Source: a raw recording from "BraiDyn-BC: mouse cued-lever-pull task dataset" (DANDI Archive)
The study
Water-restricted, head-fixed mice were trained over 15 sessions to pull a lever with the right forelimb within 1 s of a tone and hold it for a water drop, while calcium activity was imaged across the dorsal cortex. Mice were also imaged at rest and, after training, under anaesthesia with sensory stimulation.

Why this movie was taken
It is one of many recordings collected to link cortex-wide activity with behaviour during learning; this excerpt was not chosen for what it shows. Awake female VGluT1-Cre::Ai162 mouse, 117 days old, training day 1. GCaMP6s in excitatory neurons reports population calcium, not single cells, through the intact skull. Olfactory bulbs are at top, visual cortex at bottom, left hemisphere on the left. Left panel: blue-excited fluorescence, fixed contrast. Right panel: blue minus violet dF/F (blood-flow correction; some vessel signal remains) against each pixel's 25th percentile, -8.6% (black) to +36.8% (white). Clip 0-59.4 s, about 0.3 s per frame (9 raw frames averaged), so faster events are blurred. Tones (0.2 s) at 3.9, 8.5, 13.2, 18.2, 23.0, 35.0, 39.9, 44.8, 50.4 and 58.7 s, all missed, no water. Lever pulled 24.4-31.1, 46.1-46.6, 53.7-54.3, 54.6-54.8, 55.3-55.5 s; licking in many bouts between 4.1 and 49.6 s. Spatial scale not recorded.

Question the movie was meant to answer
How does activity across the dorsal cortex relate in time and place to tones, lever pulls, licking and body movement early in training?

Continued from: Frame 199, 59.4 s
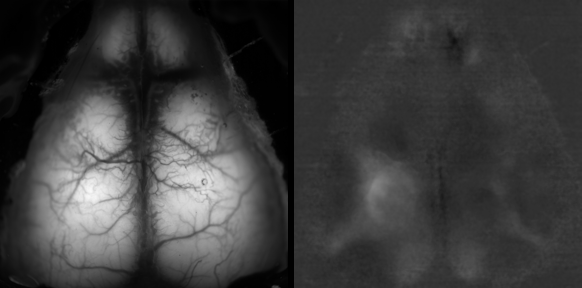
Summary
The mouse's dorsal cortex works as linked sensorimotor, midline and visual networks, read here as pooled excitatory calcium. It swings repeatedly between broad bursts and troughs lasting a second or more, and the swings follow body movement: two-second stretches with much movement average about 11% above baseline, the stillest ones about zero. Sensorimotor cortex starts active on both sides (0.0 s) and shuts down by 0.9 s. Bursts centred on trunk-hindlimb cortex follow around the first two tones (4.5, 9.3 s), but a similar burst needs no tone (17.1 s). Activity otherwise moves to lateral body maps, often during licking (12.3-13.2 s), or to visual cortex (28.5 s). It also splits into raised midline-posterior and suppressed lateral areas (34.2-35.1 s), or into whisker-related frontal and lateral areas against quiet limb cortex (42.6-44.1 s). Frontal cortex often falls first while body-sensory areas persist, and deep troughs follow (15.3, 41.1 s). Pulls at 53.7-55.5 s accompany a shift from forelimb and frontal areas to trunk-hindlimb and posterior cortex. The clip ends with the left trunk-hindlimb patch active almost alone (59.4 s). Whole-hemisphere swings probably include some residual blood or motion signal.

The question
This movie answers it partly. Tones do matter, depending on state. The seven that met a quiet cortex (3.9, 8.5, 35.0, 39.9, 44.8, 50.4, 58.7 s) were each followed within about 0.7 s by a broad rise of roughly 4-10%, more than chance alignment predicts; the three that met an active cortex (13.2, 18.2, 23.0 s) brought no comparable rise. Another novice mouse that hardly licked or pulled shows similar steps after its tones. In other mice, sound-evoked activity in visual cortex was predicted by small body movements that the sounds elicit (PMC9905016), so the response need not be auditory. Bursts at 17.1, 32.7 and 57.3 s need no tone. Pulls relate to place: trunk-hindlimb cortex is active at 24.6, 46.5 and 54.0-55.5 s, and left forelimb cortex leads at 53.4-53.7 s, fitting right-paw use, but release at 31.1 s brings no clear burst. Licking goes with lateral somatosensory activity, about three times higher than without licks, and this activity declines after the bouts ending at 14.3 and 19.9 s. It is neither necessary (54.0 s) nor sufficient (31.2, 39.6 s). Licking and body movement overlap, whisking is unscored, and 0.3 s averaging hides onset order. With all tones missed and only one early session shown, learning cannot be judged.

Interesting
1. The olfactory bulbs track visual cortex (correlation about 0.7) far better than frontal cortex (about 0.2 or less). They stay bright while cortex is suppressed (15.3 s) and fall as frontal cortex activates (41.7-44.1 s). Bulb output follows sniffing even without odour (PMC3610170), so sniffing with arousal may link them. I am fairly sure of the pattern here, although it is weaker in this mouse's other recordings, and unsure of the cause; record nasal airflow and check the violet channel.

2. Midline-posterior and lateral sensorimotor cortex can oppose each other (34.2-35.1 s), perhaps reflecting competing network states. Confidence is moderate, because blood signal could deepen the lateral dip and this is one episode. Correlate the areas across sessions with pupil and face video, and confirm with electrophysiology.

3. A two-sided trunk-hindlimb response can outlast on one side: both patches rise at 59.1 s, but only the left remains at 59.4 s. Right trunk or hindlimb movement is a guess. Body video and touch mapping of the hindlimb, trunk and whiskers would test it, and would also confirm the lateral zones as barrel cortex and the curved strips as parietal or rostrolateral visual cortex. Callosal silencing could show whether two-sided bursts need the link.

